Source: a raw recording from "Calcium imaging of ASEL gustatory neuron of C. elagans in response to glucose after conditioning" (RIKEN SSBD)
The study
Adult worms were fed overnight on NaCl-free plates with 100 mM glucose (conditioned) or without it (naive), then held in a microfluidic device while glucose at the nose was stepped. Groups are naive wild type, conditioned wild type and conditioned unc-13(e51), a synaptic transmission mutant.

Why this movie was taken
It is one of several recordings of the control group, naive wild type. It shows one adult head with the FRET calcium indicator YC2.60 in ASEL. Three panels show the same field: CFP (left), YFP (middle, same grey scale) and YFP/CFP ratio (right; blue 1.3 or less to red 2.9 or more, higher meaning more calcium; brightness follows total fluorescence). There are 241 frames over about 131 s, about 0.545 s apart, at 0.4 µm per pixel. Glucose starts at 15 mM, drops to 0 mM at about frame 101 (54 s) and returns to 15 mM at about frame 201 (109 s); these switch frames are inferred from the protocol. Images are background-subtracted and smoothed, without correction for motion, bleaching or bleed-through. Colour at dim edges or in autofluorescent tissue is not a calcium readout; movement and focus also change brightness.

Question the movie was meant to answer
Does calcium in ASEL of a naive worm change when glucose is removed or returned, and if so, how and when?

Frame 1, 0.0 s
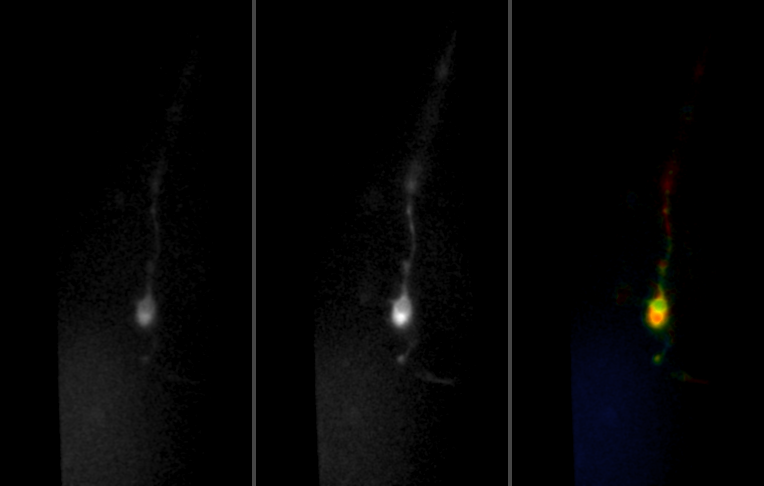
ASEL is the left member of the ASE pair of taste neurons. Its dendrite runs forward from the cell body to a ciliated ending exposed at the nose, and its axon carries output to interneurons in the nerve ring. In salt sensing, ASEL is known to be excited by rising NaCl: cGMP-gated TAX-2/TAX-4 channels in the cilium depolarise the cell, L-type EGL-19 channels regenerate the signal along the dendrite (PMC6401061), and glutamate release favours forward movement (PMC6333676). Whether a naive ASEL treats glucose steps similarly, and whether it prefers removal or return, is what this recording tests. Calcium binding folds YC2.60 and increases energy transfer from CFP to YFP, so a genuine rise should raise YFP as CFP falls.

The worm is now in steady 15 mM glucose, about 54 s before the inferred removal. ASEL starts at a high ratio in the soma, about 2.45 anteriorly to 2.7 posteriorly, so falls should be easy to detect but there is little room left on the scale for a rise. The rounded anterior part of the soma reads lower than the posterior part; it is probably the nucleus, though one frame cannot prove a calcium difference. The dendrite extends toward the nose and runs out of the imaged strip, so its ciliated ending cannot be identified here. A thin beaded process behind the soma is probably the axon. The broad low-ratio tissue posteriorly is probably autofluorescent gut, not a calcium signal.

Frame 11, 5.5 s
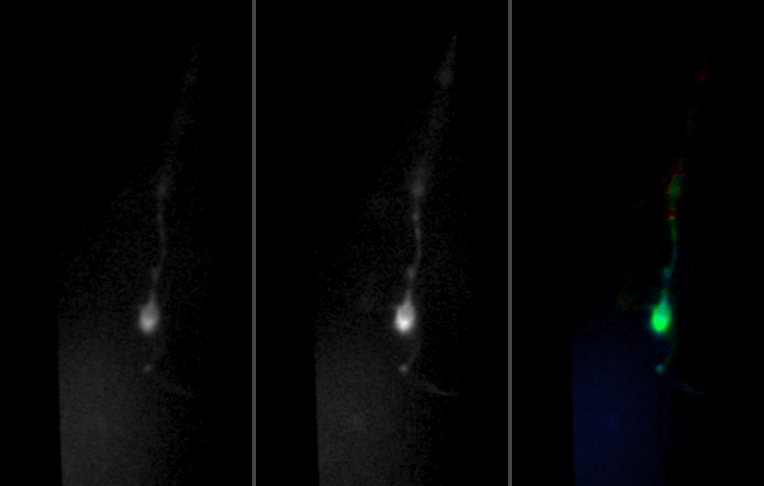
ASEL is probably clearing calcium left from activity before or at the start of recording, with pumps and exchangers outpacing entry. The posterior soma falls from about 2.7 to 2.0, with the sharpest drop in the first second, a brief halt near 2.4, then a slower decline. The proximal dendrite and the bead on the presumed axon fall too, so the change is cell-wide. Somatic CFP brightens by about a fifth while YFP dims by about a tenth, which fits loss of energy transfer and argues against focus or motion alone.

Glucose should still be a steady 15 mM, so this is not a removal response. The onset of excitation light may have evoked the starting calcium. Summed CFP and YFP stays nearly constant, so early bleaching is an unlikely cause. The posterior soma stays above the presumed nucleus through most of the fall, so the two clear together. The first frame was therefore not a resting baseline.

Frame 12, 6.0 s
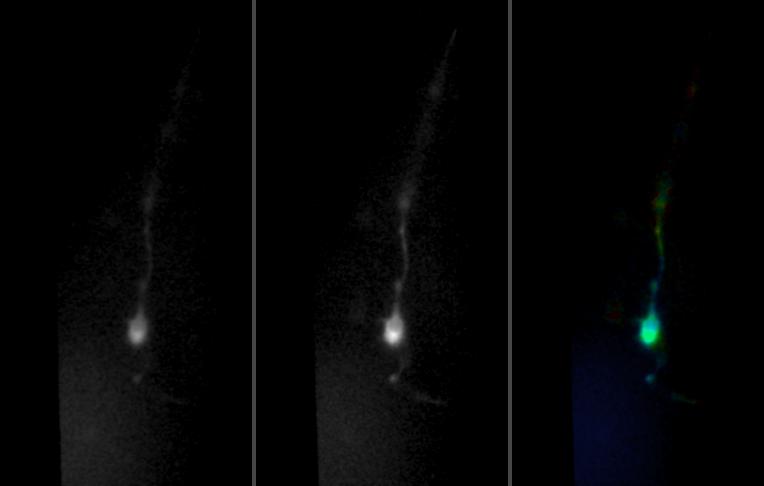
The worm moves its head: body-wall muscles probably pull it backward and sideways within the channel, carrying ASEL about one soma width (roughly 7 µm) in half a second. The soma, mid-dendritic swelling and presumed axonal bead all shift the same way. The pull brings a more anterior stretch of dendrite into view, so its clearer appearance need not mean a change of focus.

ASEL itself gives no sign of calcium entry. Its posterior soma reads slightly lower, near 1.9, and the anterior soma lower still, near 1.75. CFP brightens a little while YFP holds and their sum is unchanged, so the clearance that began at the start is probably continuing through the movement, although one half-second step is weak evidence. The higher ratios in the faint mid-dendrite are not reliable evidence of a local rise. Glucose is still nominally constant.

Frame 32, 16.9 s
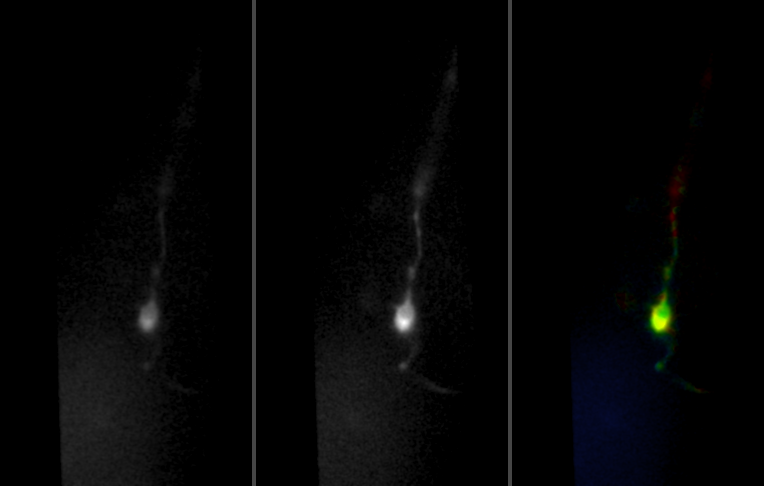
ASEL produces a large calcium transient while glucose should still be constant at 15 mM. Its soma stays near 1.9 until 9 s, jumps past 2.3 by 9.8 s and peaks near 2.9 at 11.5 s, at the top of the scale. It falls quickly to about 2.3 by 14.7 s, then rises again to about 2.45 by 16.4 s before slipping back. CFP dims as YFP brightens at the peak, and the proximal dendrite and presumed axonal bead rise too, so calcium entered cell-wide. Movement alone would not explain this.

Voltage-gated channels probably admit the calcium after depolarisation, with pumps then clearing it; the small second rise, again with YFP up and CFP slightly down, suggests a second, weaker depolarisation. At 9.8 s the dendrite and its base read higher than the soma. The bead reads lower, but autofluorescent tissue around it pulls its ratio down, and allowing for that it rises with the soma or ahead of it. Thin processes may simply load faster, so the order does not show a dendritic origin. Spontaneous activity, network input or an unrecorded flow disturbance could be the trigger, and the rise follows the 6.0 s head pull by about 3 s.

Any later glucose response must be judged against spontaneous-looking transients.

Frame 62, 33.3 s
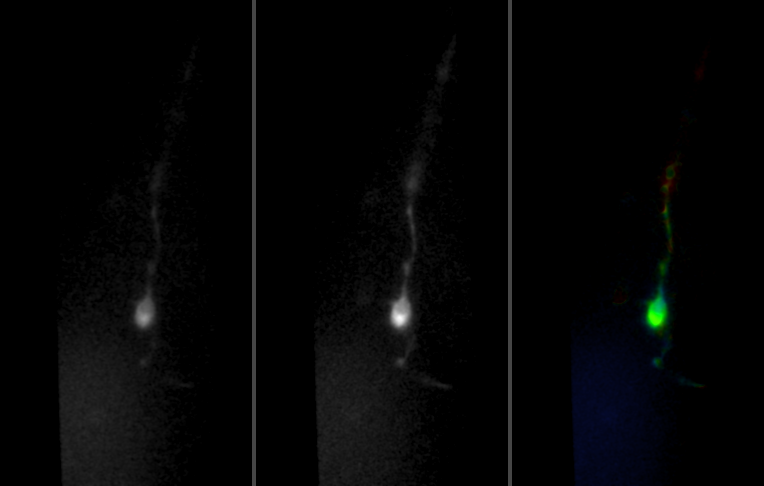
ASEL clears its first calcium load, then fires a second transient, still in nominally constant 15 mM glucose and over 20 s before the inferred removal. The soma ratio falls steadily from about 2.4 to about 1.7 by 27.8 s, below its level before the first transient. The small second rise at 16.4 s was therefore brief, with clearance soon overtaking it.

The soma then rises from 28.4 s to about 2.35 by 29.5 s, holds for roughly 2 s, with CFP dimmed and YFP brightened, and returns to about 2.15 by 33.3 s. The dendrite and presumed axonal bead rise and fall too, so entry again involves the whole cell. At 28.9 s both the dendrite's base and the bead have completed more of their rise than the soma. Because thin processes on both sides lead, this fits faster loading of small volumes as well as it fits a dendritic origin.

Fast rise and slower decay fit a brief depolarisation opening voltage-gated channels, followed by pumping. The head is still during this rise, so movement is not needed to trigger one. Recurrence suggests ongoing spontaneous or network-driven activity, but flow fluctuations remain possible. A single rise after a glucose step would therefore be weak evidence of a response.

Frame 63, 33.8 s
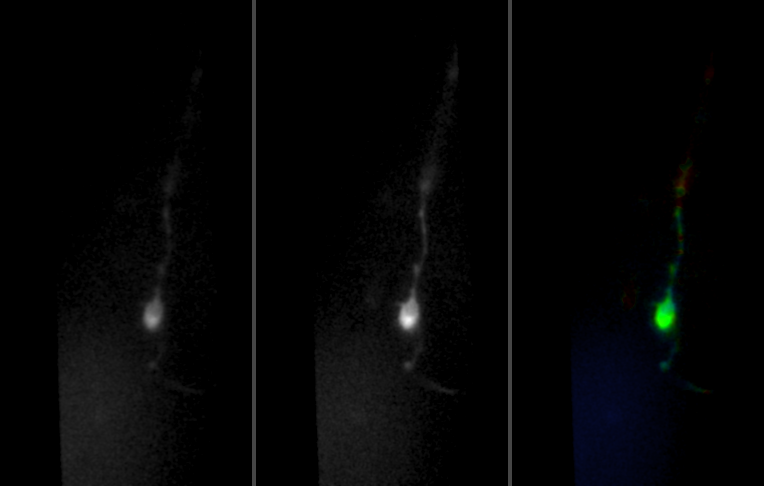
The worm shifts its head sideways by about half a soma width, probably through body-wall muscle contraction, while ASEL remains in the falling phase of its second transient. The soma, dendrite and presumed axonal bead all move the same way. The mid-dendrite moves slightly further than the soma, suggesting a small bend or tilt of the head as well as a shift.

ASEL shows no new calcium entry with this movement. Its posterior soma stays near 2.1, perhaps marginally lower, and the presumed nuclear region still reads lower. The proximal dendrite and bead also read slightly lower, which would fit continued pumping, but half a second of decay is too small to separate from movement and focus changes in such thin, dim processes.

This movement, like the one at 6.0 s, brings no immediate jump in somatic ratio. That makes motion alone a less likely source of the large transients, though it does not exclude motor-related input arriving later. Glucose is still nominally constant.

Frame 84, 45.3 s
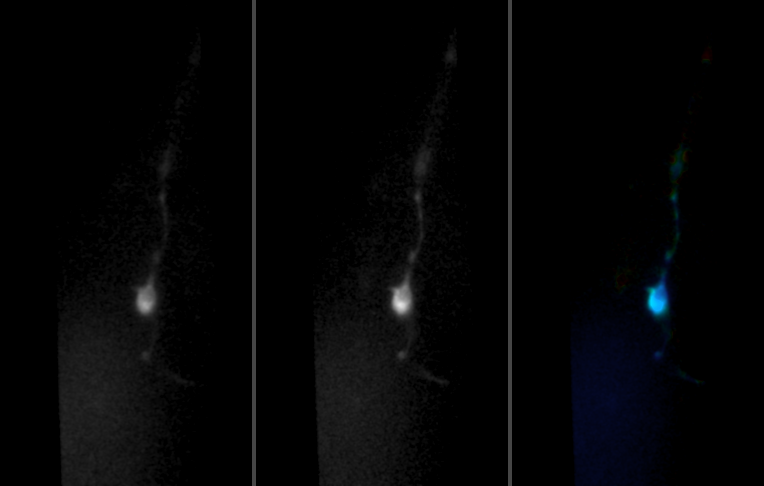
ASEL clears the calcium from its second transient with no sign of a third, returning to a low level about 9 s before the inferred glucose removal. The posterior soma falls smoothly from about 2.1 to 1.75 by 39.3 s, then only to about 1.6 by 45.3 s. The dendrite and presumed axonal bead fall too, so clearance is cell-wide. Somatic YFP dims while CFP holds or brightens slightly, as expected for calcium leaving the sensor.

This slowing decline fits extrusion and uptake into stores weakening as calcium nears rest, although slow sensor unbinding could stretch the tail. The soma ends close to its 27.8 s trough of about 1.7, making 1.6 to 1.65 the best resting estimate so far. Summed fluorescence has not fallen since the start, so bleaching probably contributes little.

The low starting point leaves ample room to detect a rise but little to detect a fall. The earlier peaks were about 19 s apart, so another spontaneous transient could coincide with the switch and mimic a removal response.

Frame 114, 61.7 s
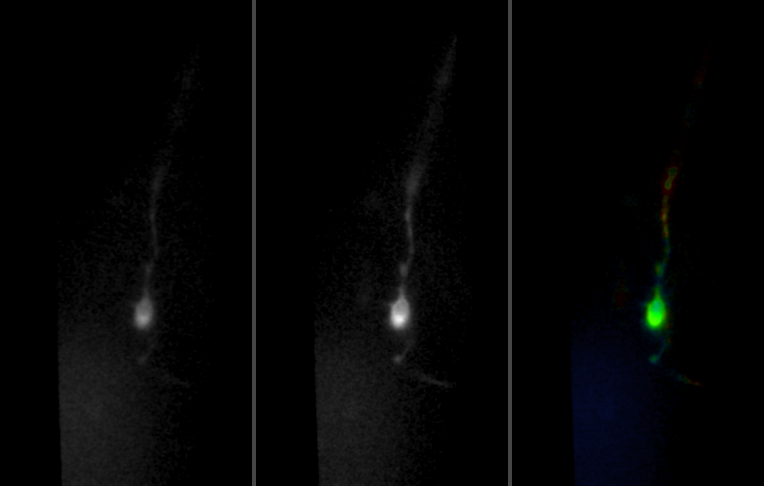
ASEL takes up calcium as glucose is withdrawn, an OFF response. The posterior soma drifts down to about 1.55 and is still flat at 54.6 s, making my 1.6–1.65 resting estimate slightly high. It then rises from 55.1 s, about half a second after the inferred switch, to about 2.05 by 56.2 s and 2.2 by 57 s, and holds there until 61.7 s. CFP dims as YFP brightens and the head is still, so this is a genuine sensor change.

The dendrite's base and proximal dendrite rise first, at 55.1 s, with the axonal bead and soma following within about half a second; that order fits sensory drive from the nose, though thin processes load fast and are noisy. The anterior soma rises less, as expected if calcium enters the nucleus slowly.

The peak does not exceed the earlier transients, but it holds for about 5 s, where those began to fall within 1 to 3 s, suggesting continuing entry. In this worm alone a third spontaneous event would be hard to exclude. In three other naive worms, however, ASEL also rises within about a second of this same moment, which makes the switch the likely trigger, although a flow artefact of switching is not excluded. Excitation by removal would contrast with salt, where ASEL answers increases and not decreases (PMC6333676).

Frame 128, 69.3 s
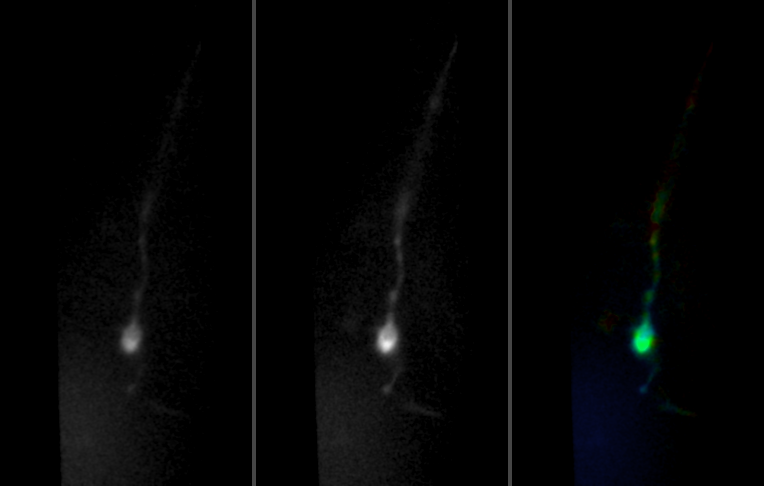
ASEL is slowly clearing calcium from the removal response, with glucose presumably now absent. Its posterior soma falls gradually from about 2.2 to about 1.95, while the presumed nuclear region drops to between 1.8 and 1.9. The presumed axonal bead falls and the mid-dendrite loses most of its very high ratio, so the decline is cell-wide. Pumps and stores are probably removing calcium only slightly faster than it enters.

About 14 s after its onset, roughly 60% of the somatic rise remains, whereas both earlier transients were back at their starting levels within 15 s of onset. That difference fits a prolonged OFF response with residual entry, and sets this event apart from the transients in constant glucose.

Late in the interval the head moves backward and sideways, carrying the soma about one soma length. The swellings along the dendrite travel with it, so the head is mostly carried along rather than stretched. The soma shows no new calcium rise with this movement; patchy high ratios in the dim dendrite are unreliable.

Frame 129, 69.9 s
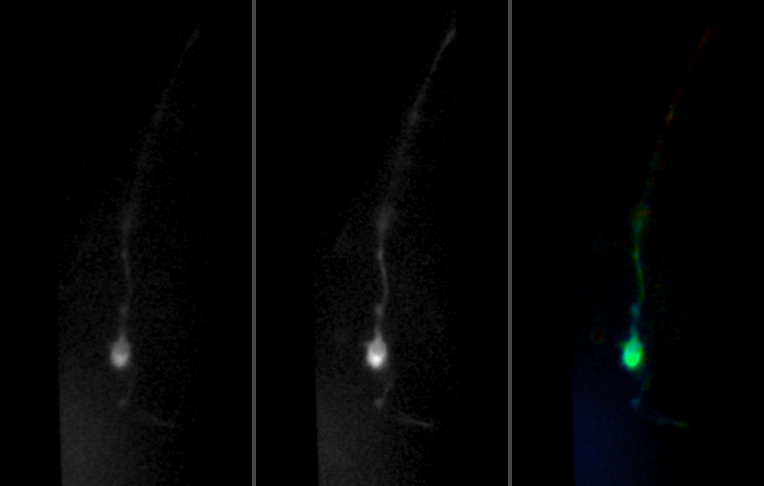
The worm is still moving its head, probably through uneven contraction of body-wall muscle, while ASEL's calcium holds steady about 15 s after the inferred glucose removal. The soma and presumed axonal bead move backward and sideways by about one soma width, roughly 7 µm. The mid-dendrite moves back equally but swings nearly twice as far sideways, so the head is bending and not only sliding. The pull also brings a more anterior stretch of dendrite into the imaged strip.

ASEL's posterior soma stays near 1.95, the presumed nuclear region between 1.8 and 1.9 and the bead near 1.6 to 1.65, so this movement brings no immediate calcium entry. The proximal and mid-dendrite lose their patchy high ratios within half a second and read closer to the soma. A change that fast during movement, without a matching fall in the soma, suggests those patches were at least partly artefact. This weakens the earlier argument for a dendritic origin where it relied on such dim segments.

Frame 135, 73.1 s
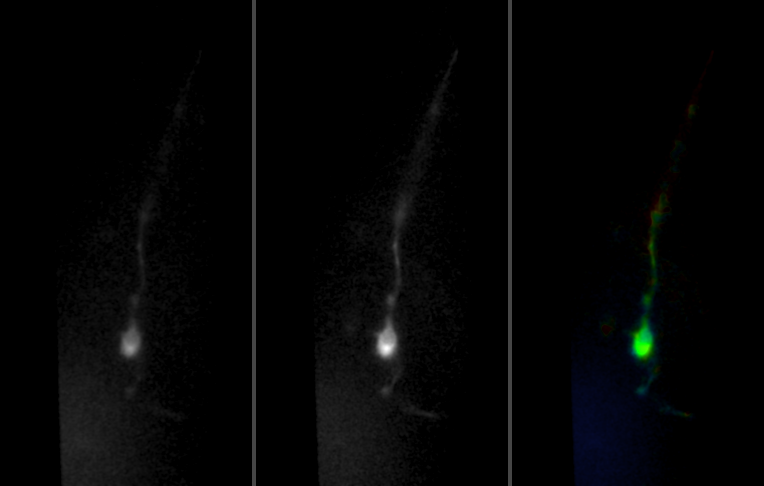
ASEL takes up calcium again about 16 to 18 s after the inferred glucose removal, interrupting its slow clearance. Its posterior soma climbs over about two seconds, from about 1.95 to 2.15–2.2 by 72.6 s, then levels off. Somatic CFP dims while YFP holds or brightens slightly, and the presumed nuclear region and axonal bead rise modestly too, so this is probably a real, cell-wide rise despite movement. The proximal dendrite reads higher from about 71.0 s, but is too dim to establish where entry began.

The increase is smaller and more gradual than the earlier transients, suggesting a modest renewed depolarisation on top of residual calcium. A fluctuating OFF response, spontaneous activity or network input could each cause it.

The head is still moving: the soma is pulled backward until 71.5 s, then slides forward and sideways by about a soma length. The rise begins within a second or two of the 68.8–69.9 s pull, and the first transient also followed a backward pull by about 3 s, so delayed motor-related input is possible.

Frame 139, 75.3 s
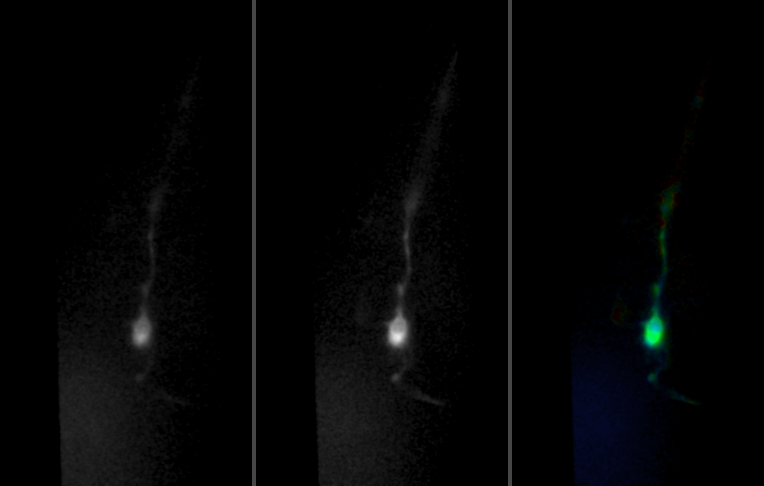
ASEL lets the small calcium rise of the last interval subside, about 21 s after the inferred glucose removal. Its posterior soma slips from about 2.15 to 2.0 over two seconds, and the presumed nuclear region returns to about 1.8, restoring the contrast between them. Removal by pumps and stores probably outpaces entry again after a weak, brief depolarisation. The soma remains well above its pre-step 1.55, so the OFF response looks prolonged and uneven.

The worm keeps moving its head, carrying the soma slowly forward and sideways by about a soma width. The soma looks slightly larger and dimmer in YFP while CFP changes little, so tilt or focus may account for part of the fall. The bead now appears continuous with the process curving away behind it, which supports its identity as part of the axon: in C. elegans nearly all amphid axons leave this way, through a commissure to the ventral side, before entering the nerve ring (PMC6748829).

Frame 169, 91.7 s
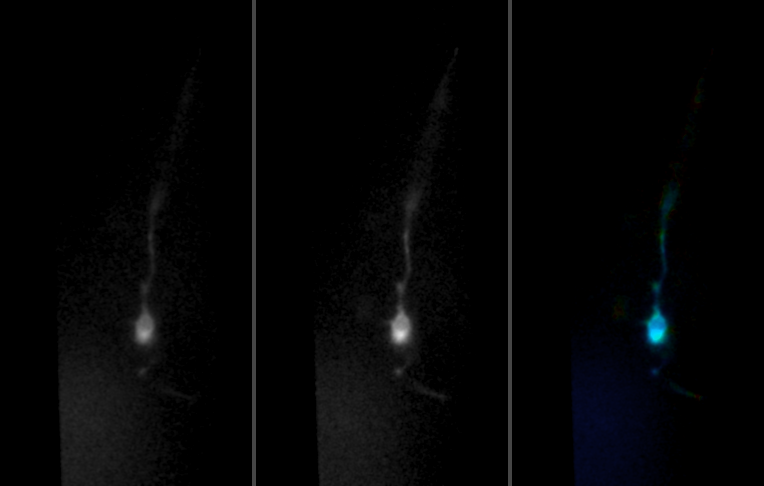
ASEL brings its calcium most of the way back to rest over about 16 s in nominally glucose-free medium, with no new transient. Its posterior soma falls from about 2.0 to 1.8 by 83.5 s, hovers near 1.75–1.8 until 89.0 s, then drops to about 1.65–1.7. The presumed nuclear region, proximal dendrite and axonal bead end lower too, and somatic YFP dims while CFP roughly holds, so clearance is cell-wide.

From a similar level, the second transient decayed in roughly half this time. Pumps are therefore probably working against a weak, fading entry, which supports a prolonged tail to the candidate OFF response. Slower extrusion after repeated loading is an alternative.

By about 37 s after removal, the soma is only slightly above its pre-step 1.5–1.55, so absence of glucose does not hold calcium high. No large transient has followed the 59.0 s peak, a longer gap than before; spontaneous-looking activity may be waning, leaving a quieter baseline for glucose return.

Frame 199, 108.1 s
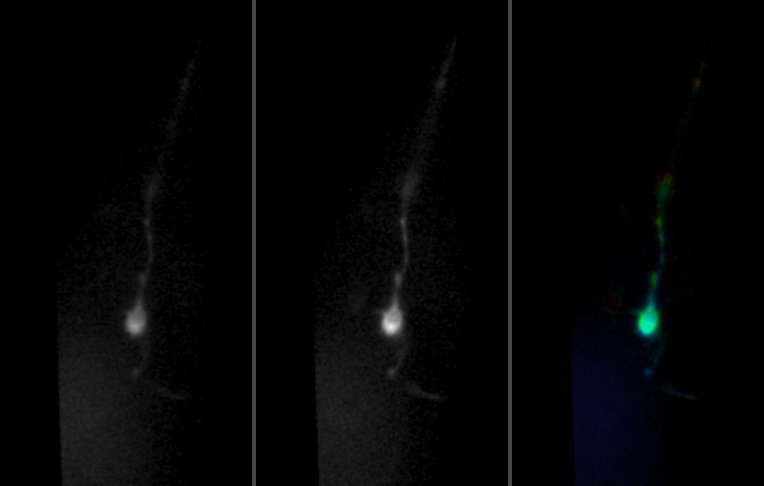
ASEL fires its largest transient so far about 41 s after the inferred glucose removal and some 13 s before its return, so my suggestion that spontaneous-looking activity was waning was wrong. The soma edges up from about 1.65–1.7 to 1.8 by 94.4 s, jumps to about 2.4 between 95.5 and 96.1 s, saturates the displayed scale (2.9) by 97.2 s and peaks at 97.7 s. Strong CFP dimming with bright YFP confirms a sensor change, and the presumed nucleus, dendrite and axonal bead rise too, so entry is cell-wide, probably through voltage-gated channels.

Clearance starts quickly: the soma reads about 2.55 at 99.9 s, 2.2 at 102.6 s and 1.85 by 108.1 s. The dendrite's base falls ahead of the soma, as expected for a thin process with more membrane per volume. Such fast recovery after the biggest load argues against tired pumps as the cause of the slow post-removal tail, favouring residual entry then.

No step is due at this moment, so the trigger is spontaneous, network-driven or unrecorded. That shows a large transient needs no glucose change, but this one collapses within seconds, unlike the sustained rise that followed removal. Glucose return will meet a still-falling baseline.

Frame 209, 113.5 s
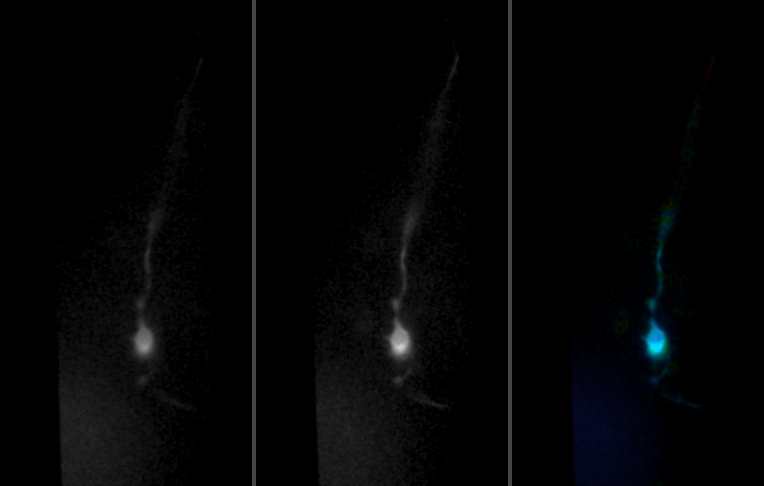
ASEL shows no calcium rise in the first 4 to 5 s after the inferred glucose return; instead, clearance from the 97 s transient appears to speed up. Its posterior soma stays near 1.9 until 109.2 s, drops to about 1.7 by 110.8 s, then eases to about 1.6 to 1.65. Somatic YFP dims while CFP roughly holds, and the dendrite falls too, so calcium is probably leaving cell-wide. The axonal bead, already low, changes little. The presumed nuclear region ends slightly lower, near 1.55.

Decay normally slows as calcium nears rest, so a steeper drop at the switch hints that returning glucose closes residual entry, the mirror of a candidate OFF response. The evidence is weak: the step is small, the switch time is inferred, and the head slides backward, carrying the soma closer to the bead and possibly altering focus. Ordinary recovery could explain most of the fall. A delayed ON rise remains possible, and would now start from a low baseline.

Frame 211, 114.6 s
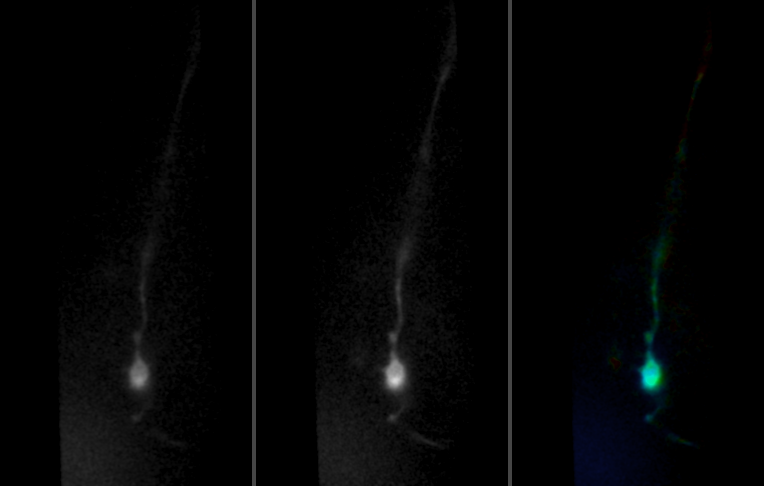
ASEL begins taking up calcium again about 5 s after the inferred glucose return, so a delayed ON response is now a candidate. The posterior soma climbs from about 1.65–1.7 to 1.75 in half a second and to roughly 1.8 by 114.6 s, and the presumed nuclear region follows. The first step comes with blur from fast movement, which dims CFP and YFP together, so the rise is still small and uncertain here.

The proximal dendrite and the axonal bead read only slightly above or at their resting values at 114.1 s and both rise by 114.6 s. They are dim and moving, so no order of entry can be read from them.

The head slides backward by about one and a half soma lengths (13 µm), continuing a pull that began about a second before the calcium. Earlier backward pulls at 6 and 69 s were also followed by calcium rises, so motor-related input is a candidate. The 97.7 s peak was about 17 s earlier, close to the spacing of the first two, so another spontaneous event is equally plausible. The residual-entry closure I suggested at return, if real, was at most brief.

